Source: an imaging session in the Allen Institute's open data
# A still image keeps changing hands in mouse visual cortex

A pattern of stripes appears on a screen and stays there, motionless. One might expect primary visual cortex (V1) to respond and then fall quiet. In this running mouse the average neuron does look like that: a brief burst, then a flat line. But the flat line hides two kinds of turnover.

First, the cells that announce the stripes fade within about two seconds, while other cells slowly switch on and hold the image for as long as it lasts. Second, when the stripes are vertical, activity jumps every few seconds from one group of cells to another with no change on the screen. The jumps look like the work of eye movements, and they partly restart the slow handover. Which cells are active therefore seems to depend on exactly where the stripes fall on the retina and on how long they have been there.

## The circuit and the experiment

V1 receives the retinal image through the thalamus, chiefly in layer 4, and passes it to layers 2/3 above and layer 5 below. Many of its neurons prefer edges of one orientation. Some, called simple cells, also care about spatial phase, meaning where the light and dark stripes lie within their small patch of the visual field.

This session followed 2,804 neurons for an hour in one three-month-old female mouse. They lay in eight planes under a 400 µm square of V1, at nominal depths of 40 to 320 µm, each imaged about 9.5 times a second. Excitatory and inhibitory neurons alike carried the calcium indicator jGCaMP8s, tethered to ribosomes to keep it in the cell body, and the two classes cannot be told apart here. Activity is given as percent fluorescence above a cell's baseline.

The mouse was in the first stage of a change-detection task in which water must be earned (Groblewski and colleagues, 2020, PMC7324787). A static grating filled the screen and switched between vertical and horizontal 339 times, after a median of 8.8 s, with no blank between. A lick within a second of a switch earned water. Each orientation came in two versions, rotated by half a turn, which for this pattern should swap black and white. Which pair was vertical is assumed from convention. The mouse ran 94% of the time, at a median of 26 cm/s. No record of eye position or pupil size was available.

## 1. Fading cells hand the image to rising cells

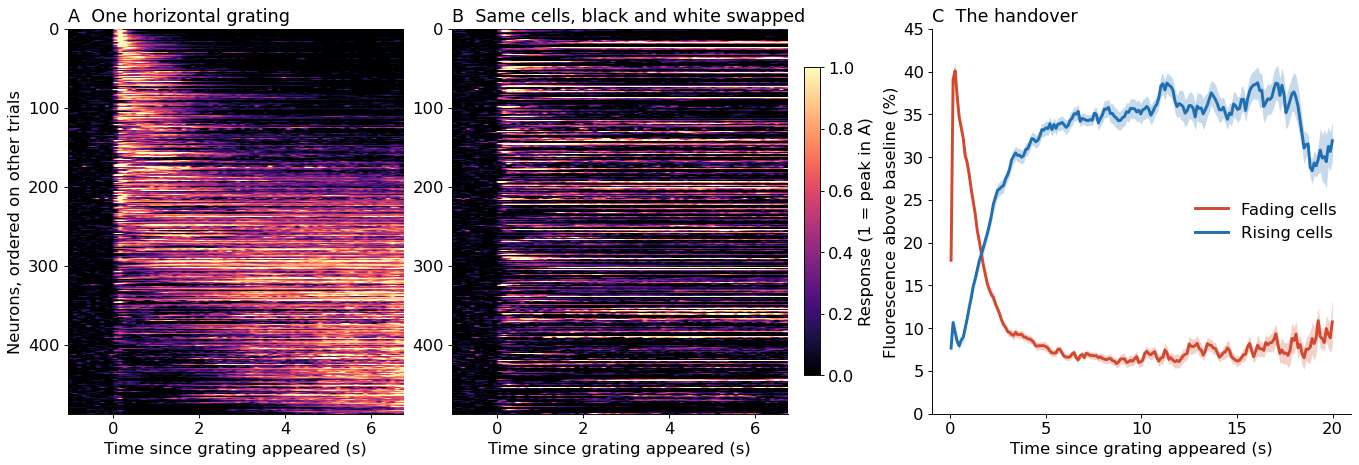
*Responses to horizontal gratings, on trials not used to choose the cells. A and B show the same neurons in the same order. Shading in C is the standard error.*

Each switch drew a short burst from the population, and 48% of neurons reliably increased their activity. What followed is clearest with horizontal gratings, on trials without licking.

For at least one of the two horizontal gratings, 538 neurons (19%) responded in the first second and then declined. These fading cells peaked at 40% above baseline within 0.3 s, had lost half their response by 1.3 s, and settled near 7%. Another 410 neurons (15%) responded more after four seconds than at first. These rising cells sat at 9% half a second after the switch, were halfway up at 2.1 s, and reached 33% at 4 to 7 s. They were still at 36% beyond 15 s, in the 27 presentations that lasted so long. The two groups are the ends of a continuum, with steadily responding cells between them.

The handover kept good time. Rising cells overtook fading cells on all 100 trials, at a median of 1.6 s, and between 1.2 and 2.4 s on four trials in five. The population average barely reflected this, holding at about 7% from the first second onward.

The slow rise is unlikely to be a sluggish indicator, because the same cells lost half their signal within 0.3 s when their grating was replaced. It was absent from the tissue immediately around them, and it was just as strong on the 19 trials in which the mouse never slowed below 15 cm/s.

Other work has found both weakening and strengthening responses in layer 2/3 during ten seconds of a drifting grating. There, parvalbumin interneurons drove the weakening and a subset of somatostatin interneurons drove the strengthening (Heintz and colleagues, 2022, PMC8873261). A similar balance may operate here without any stimulus motion. The onset would recruit inhibition that holds the rising cells down, and they would emerge as it wanes. This session cannot test that mechanism.

## 2. Swapping black and white recruits different cells

The two horizontal gratings share an orientation, yet they drove largely different populations. Of 745 neurons driven by either one after four seconds, only 64 (9%) were driven by both. Independent assignment of cells to the two gratings would give 57. Sharing was somewhat greater in the first second, at 17% of driven cells. Sustained activity in this circuit is thus dominated by phase-sensitive responses, as expected of simple cells.

The handover does not just pass the image to cells of the opposite phase. Cells that faded for one horizontal grating rose for the other only a little more often than chance.

The pattern of activity that distinguished the two gratings was highly repeatable, with correlations between separate sets of trials of 0.90 in the first half second and 0.96 after four seconds. The early and late patterns correlated with each other at only 0.28. Yet a readout trained on the first half second told the two horizontal gratings apart six seconds later on 98% of held-out trials. Choosing among all four gratings, however, it scored only about 40%, against 95% when trained on late activity, partly because the early signal still carries the previous grating.

## 3. Under vertical stripes, activity jumps around a ring

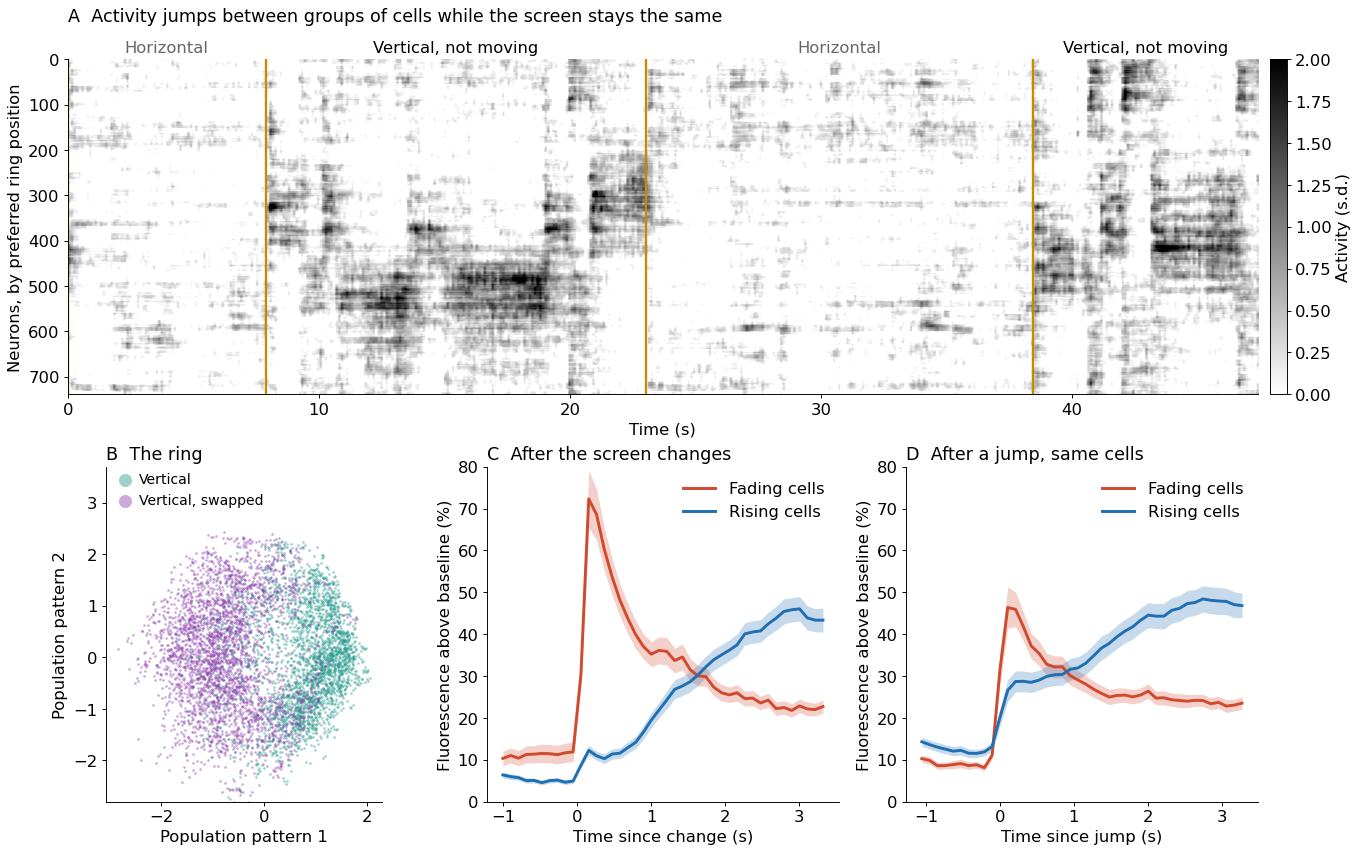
*A: the 739 ring-tuned neurons over 47 s, smoothed across neighbours in the ordering. Gold lines mark screen changes. B: each dot is one moment, placed by the two strongest patterns of population activity. C and D: cells classed by their response to a screen change, shown when the ring settled near their preferred position.*

Vertical gratings did not hold one set of cells active. A group would fire for a few seconds, then abruptly give way to another. Together these states formed a thick, closed ring, in which each group overlapped with its neighbours and the last overlapped with the first.

Position on this ring, read from one half of the cells, predicted at least a tenth of the variance of 739 neurons (26%) in the other half. No neuron passed that mark when the timing was shifted, and running and licking did as well for only 55. A typical tuned cell was active over about 135° of the ring and near baseline at its least preferred position. The upper and lower planes agreed on the current position to a median of 15°.

The population made 446 jumps of more than 45° around the ring, about 18 per minute of vertical grating, with a median size of 81°. Jumps tended to come as the mouse picked up speed, from 21 to 27 cm/s on average. But running surged just as often under horizontal gratings, where the same two activity patterns varied only about a tenth as much. That argues against movement of the brain or general arousal as the cause.

The likeliest explanation is that the ring represents the phase of the stripes on the retina. Stripes repeat, so sliding them by one full cycle returns the cortex to its starting state. Head-fixed mice make 97% of their rapid eye movements within 45° of horizontal (King and colleagues, 2023, PMC10506534). A sideways glance shifts vertical stripes across a receptive field but leaves horizontal stripes much as they were.

Two further observations fit. The two vertical gratings favoured different halves of the ring, each straying into the other's half about a sixth of the time. And a displacement from the usual position tended to survive an intervening horizontal grating, as a held gaze would. The correlation was 0.4 when the same vertical grating returned, but an unreliable 0.15 for the swapped one.

Eye movements remain an inference. The jumps were more frequent than the roughly four saccades a minute in that survey, though this mouse ran almost constantly. Preferred ring positions were also intermingled across the cortex, with no convincing trace of the orderly gradient that a map of visual space might produce.

If the inference holds, much apparent cortical noise here is faithful signalling of an unmeasured input. Late activity revealed orientation on 100% of held-out trials. It identified which horizontal grating was showing on 100%, but which vertical grating on only 85%.

## 4. Jumps partly restart the handover but do not prompt licking

Cells kept their temporal character when a jump, rather than the screen, brought their preferred phase. Among ring-tuned cells, those that faded after a screen change also faded after a jump, from an early average of 39% to 24% over about three seconds. Those that rose after a screen change also rose after a jump, from 29% to 47%. Across 704 cells, the tendency to rise or fade correlated at 0.44 between the two kinds of event.

The handover therefore appears to be timed from the arrival of a cell's own input. That makes reward expectation, or a slow pupil response to the switch, an unlikely sole explanation. The restart was only partial, however. Rising cells began at 29% after a jump, against 12% after a screen change. Many were already partly driven before the jump, and the gap halved when activity arrived from the far side of the ring.

Jumps also produced a population burst about three quarters the size of the burst after a real switch. Yet the mouse licked within 1.5 s of only 4% of jumps, no more than at random moments, against 29% of switches, counting events with no recent licking. The total size of the V1 burst seems a poor guide to what the animal treats as a change. It may rely on orientation, which a glance preserves, or discount the results of its own movements.

## 5. Cells that hold the image are commonest at depth

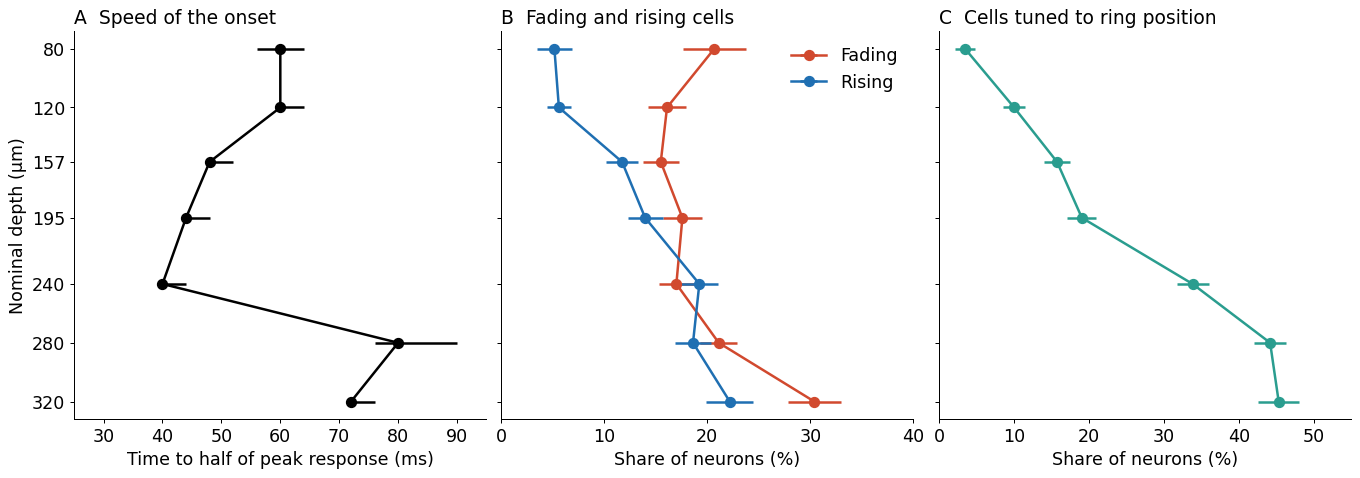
*Bars show 95% intervals in A and standard errors in B and C. The top plane, with only 35 neurons, is omitted.*

Fading cells were common at every depth, but rising cells were not. At 80 to 120 µm, 17% of neurons faded and 5% rose. At 240 to 320 µm, 22% faded and 20% rose. Ring tuning grew more steeply still, from 8% of neurons at 80 to 120 µm to 45% at 280 to 320 µm. Deep cells were noisier to record, and both gradients held among cells with similar noise.

Timing followed a different order. Because switches fell at varying moments between imaging frames, the average onset can be resolved more finely than the frame rate. Responsive cells at 240 µm reached half their peak first, at about 40 ms. Cells above followed in sequence, at 44, 48 and 60 ms. The two deepest planes took 80 and 72 ms, but only about 60 ms if the surrounding tissue's glow is not subtracted. The differences are more trustworthy than the absolute times. The 20 ms gap between 240 and 120 µm is especially secure, since those planes were scanned simultaneously.

This resembles thalamic input arriving near 240 µm and spreading from there. Cell bodies also widened, from about 13 µm across in the middle planes to 15 µm in the deepest, as they might on entering layer 5. These depths are shallow for layers 4 and 5, so the labels are a guess. Whatever the layers, the superficial cells favoured what had just changed, while deeper cells also kept reporting what was still there.

## 6. The onset burst is the same on hits and misses

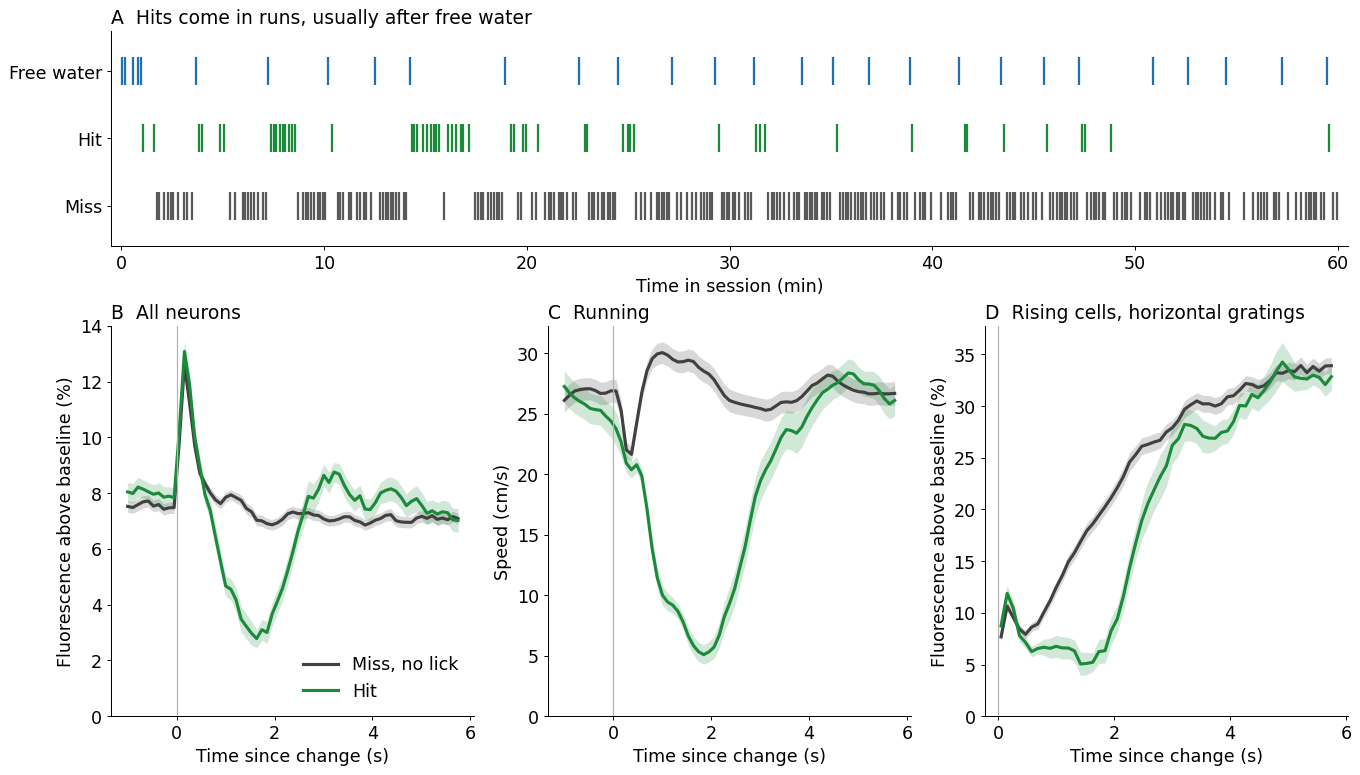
*A: the outcome of every switch. B to D: means and standard errors.*

The mouse earned water on only 56 of 310 eligible switches, but it was not guessing. It licked in time on just 1 of 55 sham changes. It worked in runs, hitting 63% of switches that followed a hit and 2% of those that followed a miss. The free drop given after ten misses revived it, and 16 of 24 such drops were followed by a hit. Its licks were slow, so 33 further responses came within 1.5 s without earning water.

The cortical burst did not follow these swings. In the first quarter second, mean activity rose by 4.4 percentage points on hits and 4.3 on misses without licking. The pattern of the burst across cells did not predict the outcome either. Activity before the switch predicted it weakly, ranking a hit above a miss 65% of the time, which may reflect recent drinking or time in the session.

Even on the 204 misses without a lick, the mouse braked by 4.8 cm/s about a third of a second after the switch. It did not brake at sham changes. The change evidently reached the motor system, if only as a reflex, so most misses probably reflect disengagement or a weak habit of licking.

Cortex did differ once the mouse slowed to drink. Mean activity dropped by more than half. Rising cells stayed at 6% between 1.3 and 2 s, when they would otherwise have reached 19%. As running resumed they caught up quickly, reaching 27% against 30% by 3 to 4 s. The process behind the rise may advance while the cells' output is held down, although the whole population also overshot then.

Drinking and slowing cannot be fully separated. Away from licking, rising cells were about a third less active at a standstill and nearly constant across running speeds, although the 12 individual stops that could be tested showed no reliable drop. A loss of the disinhibition known to accompany running is a plausible contributor.

## 7. Over the hour, fading cells weaken modestly

Between the first and last quarter hour, the early response of fading cells fell by 17%, a decline that held after allowing for running speed and hits. The plateau of rising cells fell by only 4%. On trials without licking, however, it fell by 9%, and the two groups no longer differed reliably. The focal planes moved by no more than 1.5 µm and overall brightness fell by about 5%, so optical drift is an unlikely cause.

Cortex changed far less than behaviour. The population burst across all switches went from 4.3 to 4.1 points, while the hit rate fell from 29% to 6%. The late pattern for each horizontal grating stayed recognisable, correlating at 0.68 and 0.78 between the first and last quarter. Fading cells may accumulate a slow habituation, though a small drift in gaze could also contribute.

## 8. Without a grating, other cells take over

About 20 s of presumably blank screen preceded and followed the task, so these observations are tentative. Mean activity was lower then, about 5% against 7%. But 98 neurons were unusually active in the opening period, and a third of them were again an hour later, against 4% of all neurons. The group reached 28% in the closing period, against 9% under late-session gratings, with the mouse running fast in both cases. It made up 11% of neurons in the top two planes and 3% below. Some may be VIP interneurons, which are known to favour low contrast and running (PMC7591255), but their identity is unknown.

The ring largely collapsed without stripes, leaving a faint trace. Cells preferring similar ring positions correlated at 0.04, against 0.01 for cells preferring opposite positions, a difference beyond shuffles. Under vertical stripes the values were 0.20 and −0.10. Shared wiring may link cells of like phase, but it did not sustain the ring on its own.

When the last vertical grating vanished, the population swung 157° to nearly the opposite side of the ring and stayed there for about two seconds. A negative afterimage would do this, as an adapted retina reports dark where there had been light. It happened only once, and no comparable reversal appeared when a horizontal grating replaced a vertical one.

## What this adds up to

In this one mouse, a steady level of V1 activity concealed a continual exchange of the cells producing it. Fading cells marked a new image at all depths, and rising cells, mostly deeper, marked one that had stayed. Both were highly specific to stripe position. Whether training shapes this division is unknown, but it was already present in an animal that acted on fewer than a third of the changes it was shown.

